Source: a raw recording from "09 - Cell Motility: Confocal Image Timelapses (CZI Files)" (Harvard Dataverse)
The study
Live cells carrying a constitutive red fluorescent reporter were imaged hourly in hydrogels (3D culture inferred) to track cell motility. Species, cell type and gel composition are not stated. Conditions are Control, Stiff and CondMed (inferred: untreated, stiffened gel, conditioned medium), each with three gels and three fields per gel, in four sessions.

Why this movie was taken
It is one recording of that collection: Control, gel 1, field 2, 37-45 h session. Both panels show the same 639 µm field (10x/0.30 confocal, 1.07 µm/pixel). Left, grey: red reporter, maximum projection of 27 planes (nominal step 5.67 µm), so depth is lost. Right: the same signal in red over brightfield (middle plane only), used by the authors to track gel drift. 9 frames, 1 h apart, over 8 h; file clocks suggest about 2 h later than labelled. What hour 0 marks is unknown. Contrast is fixed; the brightest parts saturate. Drift in xy and focus is uncorrected: motion shared by the whole field is gel or stage drift, and cells may brighten or fade by changing depth. Brightfield also shows objects outside the imaged depth, so lack of red does not mean lack of reporter. Large round outlines are unidentified.

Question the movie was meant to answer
Do the cells in a control hydrogel move or change shape over these 8 h, beyond any shared drift, and how do individual cells differ?

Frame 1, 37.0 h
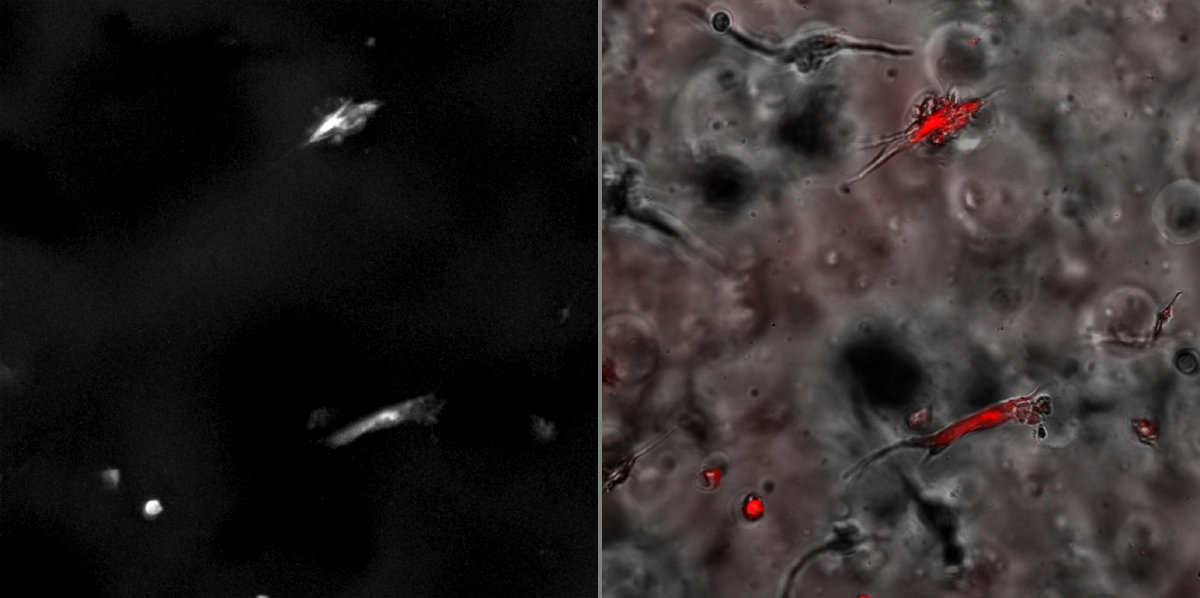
These cells are living within a hydrogel, where they have to pull on, squeeze through or open up the surrounding network in order to move. In other 3D cultures, elongated mesenchymal cells extend actin-driven protrusions, grip the matrix through integrins, contract with actomyosin and often clear a path with proteases; whether this gel permits all of that is not stated. The constitutive reporter shows where cell bodies lie, not how active they are. Hourly imaging will test whether cells in the control gel advance, or only reshape in place.

By 37 h several cells have already spread and polarised. The upper reporter-bright cell, or tight pair of cells, has a ruffled, lobed body and sends two thin processes roughly 70-90 µm into the gel, the longer ending in a fine filament beside a small dark knob. The lower one is a spindle with a slender tail that forks near its end and, at the other end, a cluster of knobby lobes, possibly blebs or a protrusive front. Direction of travel cannot be read from one frame. Other spindle cells, including one near the top with two long arms, show little or no reporter, perhaps because they lie outside the imaged depth or express it weakly. Small, compact reporter-positive bodies lower down are probably unspread, rounded or dying cells, one of them with a clear lobe that holds little reporter, so the population is already mixed.

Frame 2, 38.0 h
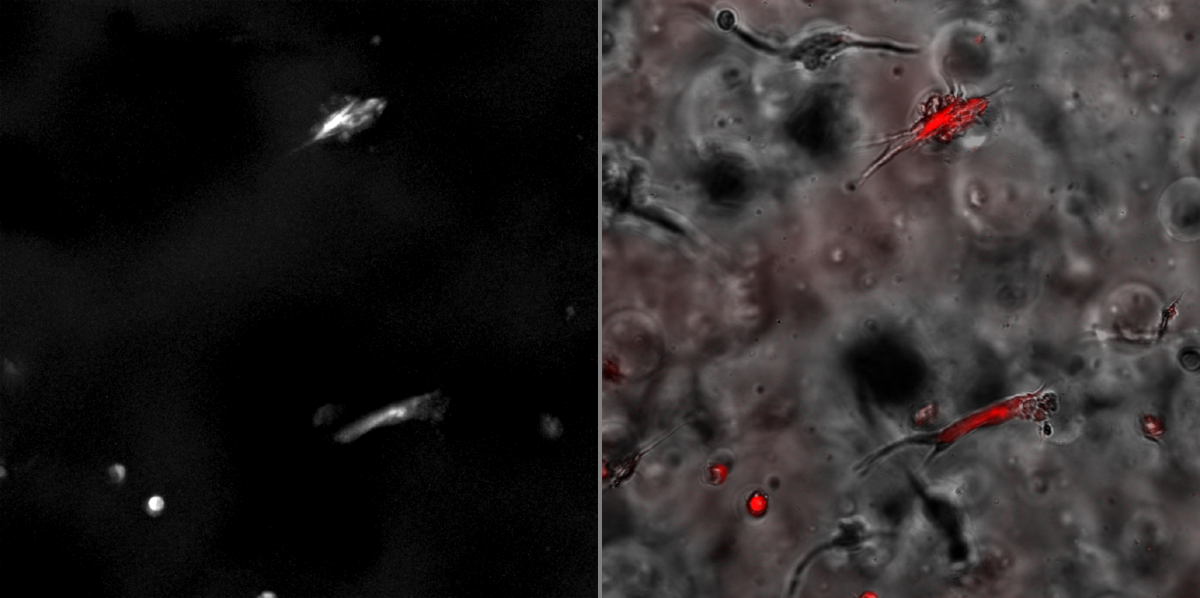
The cells hold their ground during this hour but rework the ends of their processes. Cell bodies, the rounded cells and specks in the gel all shift together by roughly 6 µm, so most of the apparent movement is gel or stage drift rather than migration.

The lower spindle draws in the longer prong of its forked tail by about 8 µm relative to gel specks, so the two prongs now end nearly level, while its reporter-filled body stays within about a micrometre of its place. Probably that prong lost its grip and contraction or membrane recoil shortened it; tilting out of the brightfield plane could look similar, although both prongs remain sharp.

The upper bright cell keeps its long process at nearly the same reach, but the fine filament at its end has swung from one side of the knob toward the other. A tip that changes direction without gaining length fits local probing better than a fixed anchor. Its opposite, lobed end looks blunter in the reporter, so the cortex there could be active while the body stays put. The compact bodies have not spread.

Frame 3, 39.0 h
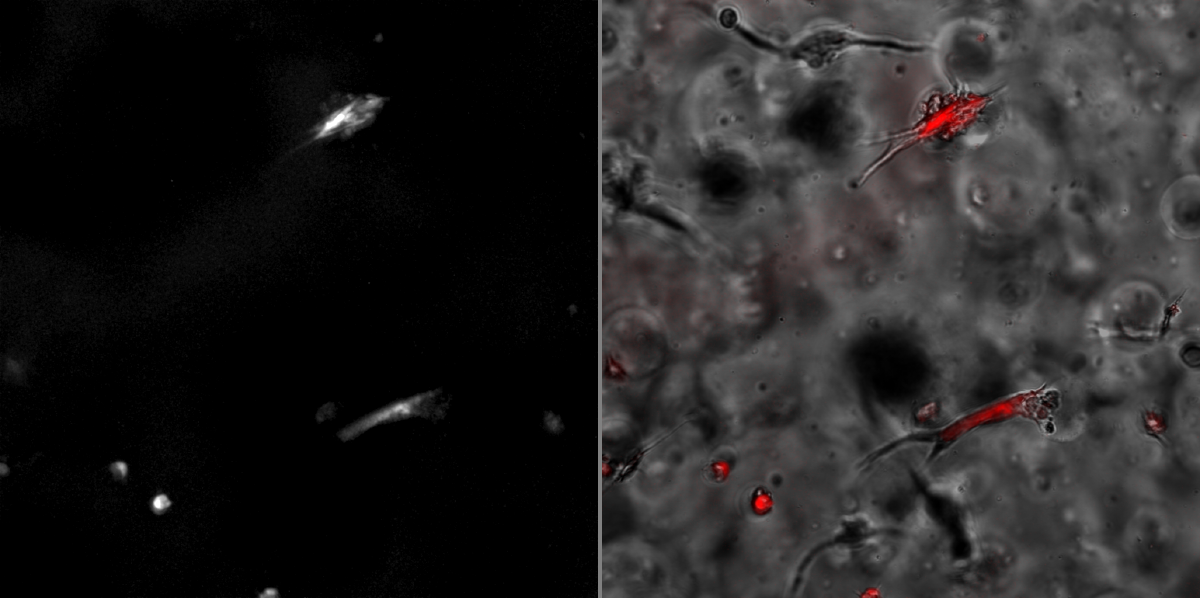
The cells still keep their positions, while several of their ends are remodelling. Gel specks and most cell bodies shift together by about 4 µm, so there is no clear net migration. The upper reporter-bright cell pushes the thin end of its long process a few micrometres further, until it meets the small knob, and the end looks sturdier than an hour ago; probably actin has filled the fine filament that was probing there. Its opposite, lobed end now tapers to a point, so the earlier blunting did not last; the cortex there probably protrudes and withdraws without pulling the body along.

The two-armed cell at the top is extending: the shaft of one arm gains roughly 5 µm beyond drift, with a fainter thread reaching further, while its knobbed opposite tip stays put, though a focus change could expose more of the arm.

The lower spindle's body moves with the gel and its tail prong has not grown back, so that shortening has lasted. A fine dark spike now runs from the underside of its knobby end toward a separate dark lobe, possibly a new protrusion. The brightest compact cell's reporter looks less round and shifts a few micrometres extra, possibly by rolling or changing shape, without spreading.

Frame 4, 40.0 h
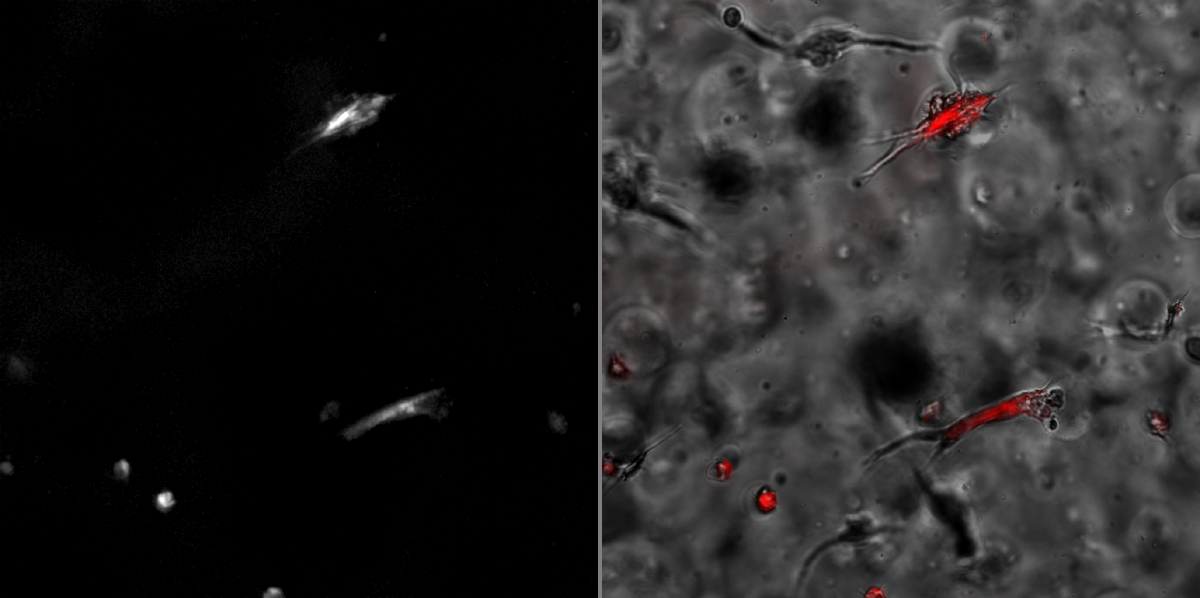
The cell bodies remain in place through a third hour, with activity confined to their edges. Gel specks shift about 4 µm together, and the upper cell's long process keeps its reach but splits at its end: a thicker stub now points to one side of the knob while a thin prong still runs to the other. Splitting of this kind fits a tip that keeps testing the network around an obstacle or grip point, although force is not measured here, and the two prongs could lie at slightly different depths. The body neither shortens nor lengthens clearly.

The two-armed cell continues to lengthen its arm, by roughly another 5 µm beyond drift, so that the arm now approaches the rim of a round outline. A second hour of growth in the same direction makes a chance focus change less likely, without excluding it.

The lower spindle's forked tail changes by only a micrometre or two, while its knobby end looks slightly more compact, with one lobe a couple of micrometres nearer its neighbours and the fine spike beside it still present. That could be cortical turnover, but a small focus change would look similar. The compact cells still do not spread. The diffuse reporter-channel haze between cells fades without any cell outline, so it is not evidence that cells lost reporter.

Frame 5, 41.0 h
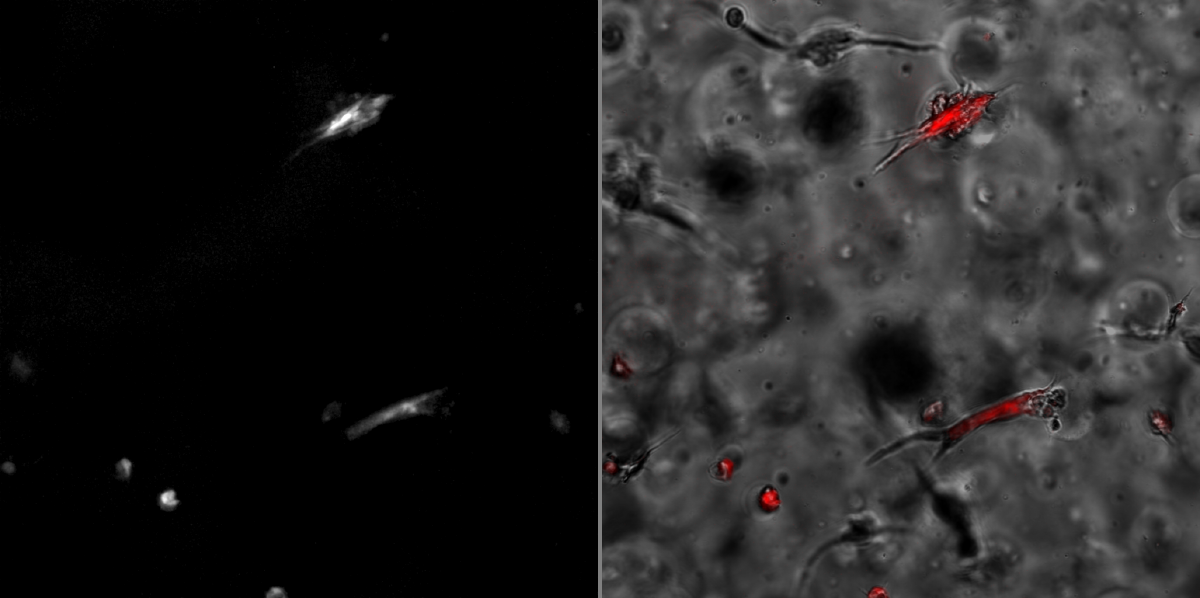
The upper bright cell has let go at the end of its long process, the clearest cell-driven change so far. At 40 h the process ended in two prongs beside a small dark knob. The knob has since moved only about 2-3 µm with the gel specks, while both prongs are gone and the process now ends about 15-20 µm short of it. Both the knob and the process remain in focus, so a depth change is a weaker explanation than retraction. The neighbouring branch and the cell body keep their places, so this is local withdrawal rather than migration. Probably the distal adhesions failed and actomyosin contraction or membrane recoil shortened the process. The knob could be a cell remnant or a gel particle that the process had touched.

The lower spindle also tidies its tail: the two prongs of the fork have merged into one tapered end, about 15 µm shorter than the longer prong was at 37 h, while its body follows the drift. The two-armed cell's arm gains only a micrometre or two. The brightest compact cell looks notched but has not spread.

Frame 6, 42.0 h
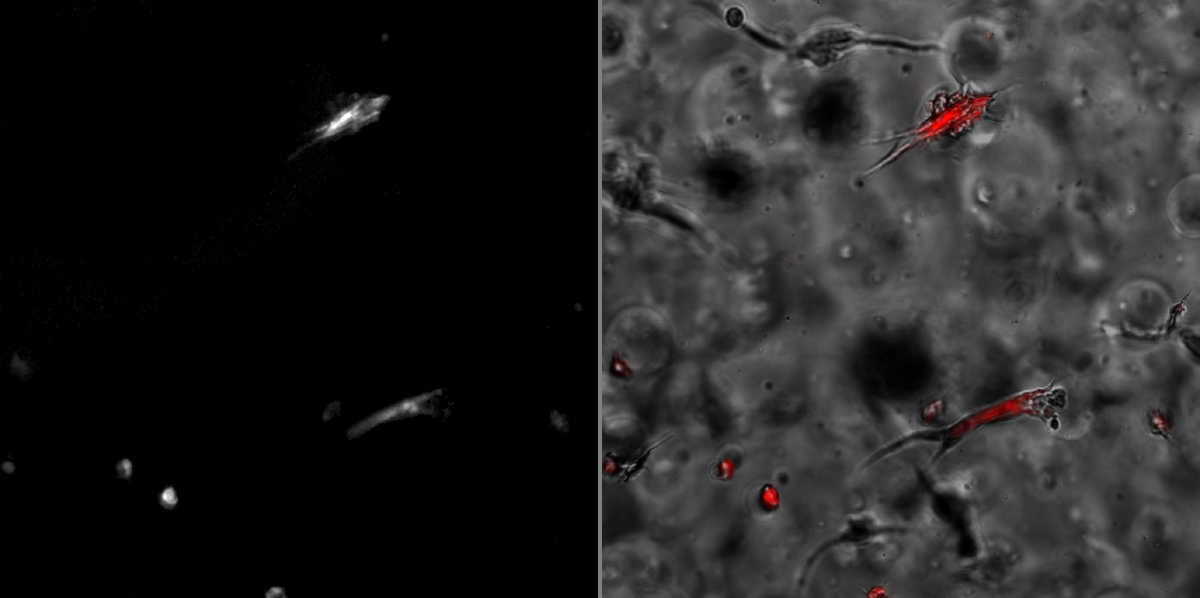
The upper cell has re-extended the process that had pulled back, so the withdrawal an hour ago was reversible. Gel specks and the small knob barely move this hour, yet the process sends a thin end about 10 µm forward, leaving it roughly 10 µm from the knob's centre. The new end passes to one side of the knob, along the line the thicker stub held at 40 h. The cell body and the neighbouring branch stay in place. Probably actin-driven protrusion refilled a track left in the network, or followed matrix it could still grip; the thin process bending briefly out of the brightfield plane remains an alternative.

A knob that stays put while the process leaves and returns fits a gel particle or deposited remnant better than a living tip.

Fine spikes at the opposite end look more distinct, one reaching clearly away from the body, possibly new protrusions or better focus. The brightest compact cell's notch has become shallower but is still visible, and the cell remains unspread. The lower spindle does not migrate, and its tail keeps its single tapered end.

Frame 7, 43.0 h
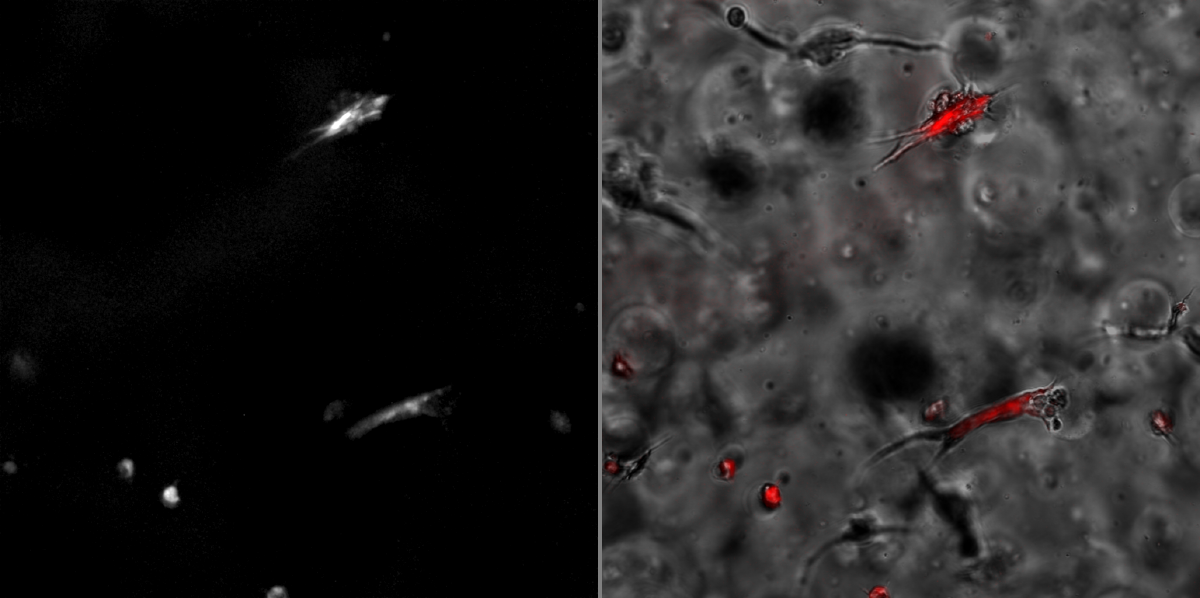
The upper bright cell reworks both its long process and its flank while its body largely holds position. In brightfield the end of the process again lies roughly 15-20 µm short of the knob it nearly reached an hour ago, and the knob itself shifts only a micrometre or two, like nearby gel specks. The end has now gone back, out and back over three hours, which would fit repeated probing by a fine protrusion that grips poorly, with actin growth alternating with contraction or detachment. The faint outer limit of reporter along the process does not clearly shorten, so the reversal involves only the thin, dim end, and bending out of the brightfield plane remains a real alternative.

On the flank away from the process, a pale, granular cluster about 20 µm across appears, and the reporter there falls sharply. Because the reporter is projected through depth, cytoplasm has probably left this edge; the grains could be blebs, vesicles or collapsed membrane, which brightfield cannot separate.

The two-armed cell holds or slightly extends its arm, and the lower spindle follows the small shared drift. The brightest compact cell shows a thin reporter-bearing spike on its outline, as if its cortex were still active, but it remains unspread. The diffuse haze returns without cell outlines, so it does not indicate rising expression.

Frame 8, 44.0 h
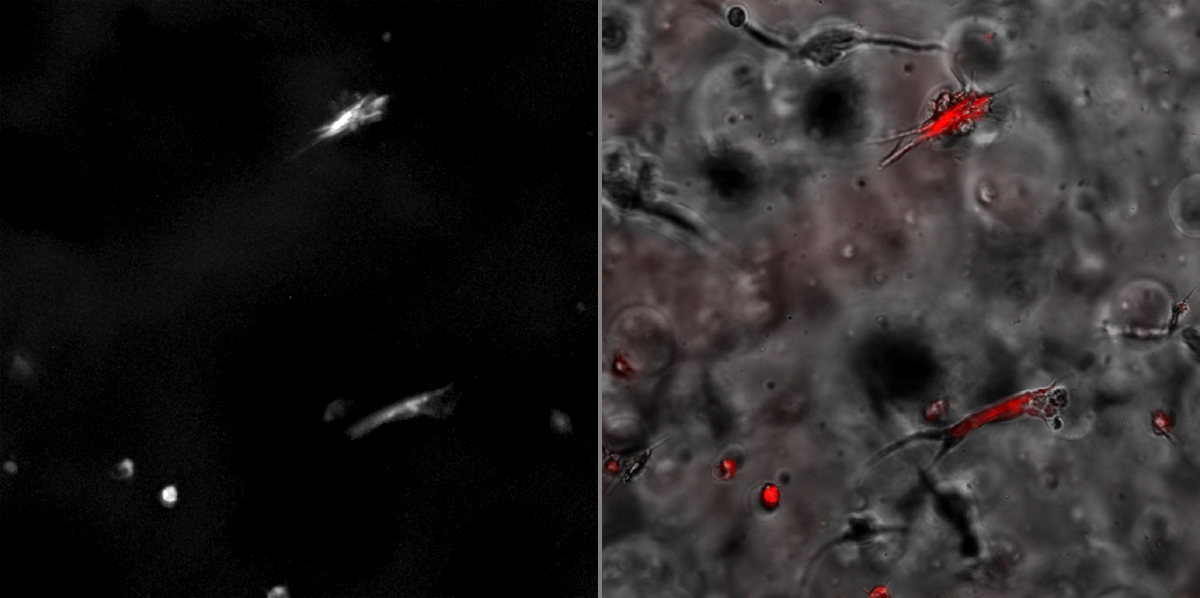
The upper bright cell keeps drawing in its long process without moving its body appreciably. Gel specks and the two-armed cell shift only a micrometre or two, while the continuous shaft of the process now ends about 10 µm closer to the body than an hour ago; a small bright bead sits just beyond it, at the old line. The shorter branch beside it stays in place. Two successive hours of shortening fit slow retraction by contraction or weakened adhesion better than hourly probing, and a bead at the end fits a membrane swelling on a thinning tether. The faint reporter along the process shortens little if at all, so tilting out of the brightfield plane is still possible. The pale granular cluster on the cell's flank persists, with little reporter in it, so it was not a passing flicker.

The brightest compact cell has lost its corners, spike and notch and rounded up, again reversible cortical reshaping without spreading. Its neighbour's clear lobe, visible in brightfield since the first hour, now shows a thin rim of reporter around a dim centre: possibly cytoplasm surrounding a vacuole or filling a bleb, or a faint rim that has only now become bright enough to see, because reporter signal is rising in other cells as well. The lower spindle remains in place with its tail and knobby end. The stronger diffuse haze has no cell outlines, so it does not report expression.

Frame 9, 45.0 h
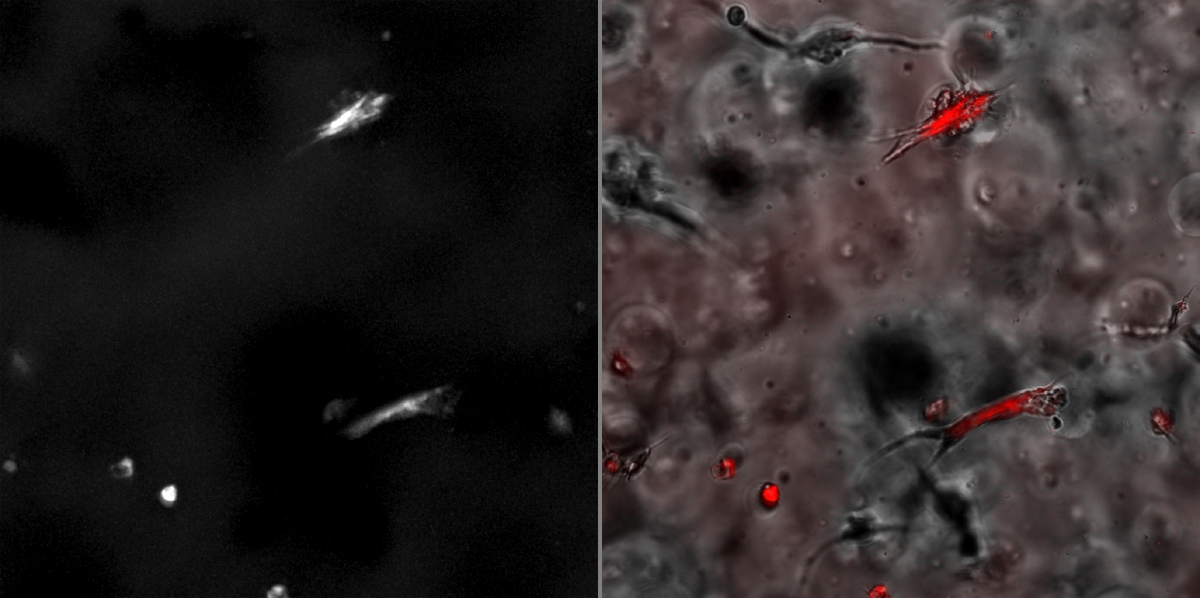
The upper bright cell goes on withdrawing its long process, more slowly, and leaves a bead behind. The continuous process now ends a further 3-5 µm back, about 33 µm from the knob, while the bead that sat at its end an hour ago stays with the gel specks and is now separated from it by a visible gap. This looks like a retracting membrane tether shedding or stretching away from a swelling: in other migrating cells, vesicles form at the tips and junctions of retraction fibres and stay behind (PMC11473597), though here the bead carries no marker, and a thread too thin or too far out of focus to see may still join it to the cell. The shorter branch beside it keeps its place.

The lower spindle keeps its shortened tail, reporter-filled body and knobby end, with slight changes among the lobes; the fine spike beneath them is now faint. The compact cell with a dim centre shows a more complete rim of reporter around its clear lobe, which favours a vacuole or stable bleb over a brief flicker. None of the compact cells has spread.

Over 8 h, then, the elongated cells remodel their ends without measurable migration, while compact cells only change outline. The brighter haze lacks cell outlines and does not indicate expression.

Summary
In this control hydrogel, elongated cells and small compact cells share the matrix, and over 8 h the elongated ones remodel their ends while their bodies stay put. To advance, a cell in 3D must usually extend, grip, contract and release its rear; here only extension and withdrawal are visible. From 37 to 41 h the whole field drifts, then nearly stops. The upper bright cell's long process swings, touches and forks around a small knob until 40 h, ends 15-20 µm short of it at 41 h, sends a thin end back toward it at 42 h, then withdraws from 43 to 45 h, finishing about 33 µm from the knob and leaving a small bead in the gel. At 43 h its flank also loses reporter and gains a pale granular cluster that persists. Weak adhesion under actomyosin tension would probably explain the retraction, but neither was imaged. The two-armed cell's arm lengthens by roughly 10-15 µm, mostly from 38 to 40 h, and stays extended. The lower spindle keeps its body and knobby end but its forked tail shortens by about 15 µm by 41 h and becomes a single taper. Compact cells change outline reversibly; one carries a clear lobe throughout, with a reporter rim visible from 44 h; none spreads. Cell signal and haze dim together until 42 h and recover together, and the haze does the same in other control gels, so this is probably an imaging effect rather than changing expression.

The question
The movie answers this partly. Cell bodies do not migrate measurably: from 37 to 45 h gel specks shift about 18 µm and the upper cell, lower spindle and brightest compact cell go with them, leaving at most about 5 µm of their own. Shape does change, and differently between cells: the upper cell's process shortens (compare 39, 41 and 45 h), the two-armed cell's arm lengthens (37 to 41 h), the lower spindle's tail shortens (37 to 41 h), and compact cells only reshape their edges. Staying put is not a rule for the condition: in another field of the same gel, a cell shifts its body by roughly 10-15 µm while withdrawing and later regrowing a process. Changes in depth remain unresolved, especially for thin processes. Few cells, hourly sampling and few fields cannot describe the control condition or compare it with others.

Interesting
1. The upper cell's process leaves a knob that stays with the gel, and later a bead that does the same. The bead could be membrane shed from a retraction fibre; the knob, already there at the start, could be an older remnant or a gel particle used as a grip. The shortening is moderately certain, because the faint reporter along the process shortens little; the identity of knob and bead is uncertain. A membrane dye with fluorescent gel beads, imaged every few minutes through depth, would separate retraction, tilt and matrix recoil.

2. The two-armed cell lengthens one arm up to the rim of a round outline without moving its body. The outline might guide or stop the arm, or they may merely overlap. Confidence is low. Labelling the gel and imaging in 3D would show whether they touch.

3. The lower spindle's knobby lobes carry little reporter beside its filled body and persist for 8 h. They could be long-lived protrusions, fragments or another cell's debris; rapid blebbing is less likely, but hourly frames could miss turnover. Confidence is low. Membrane and annexin V labels with faster imaging would distinguish these.

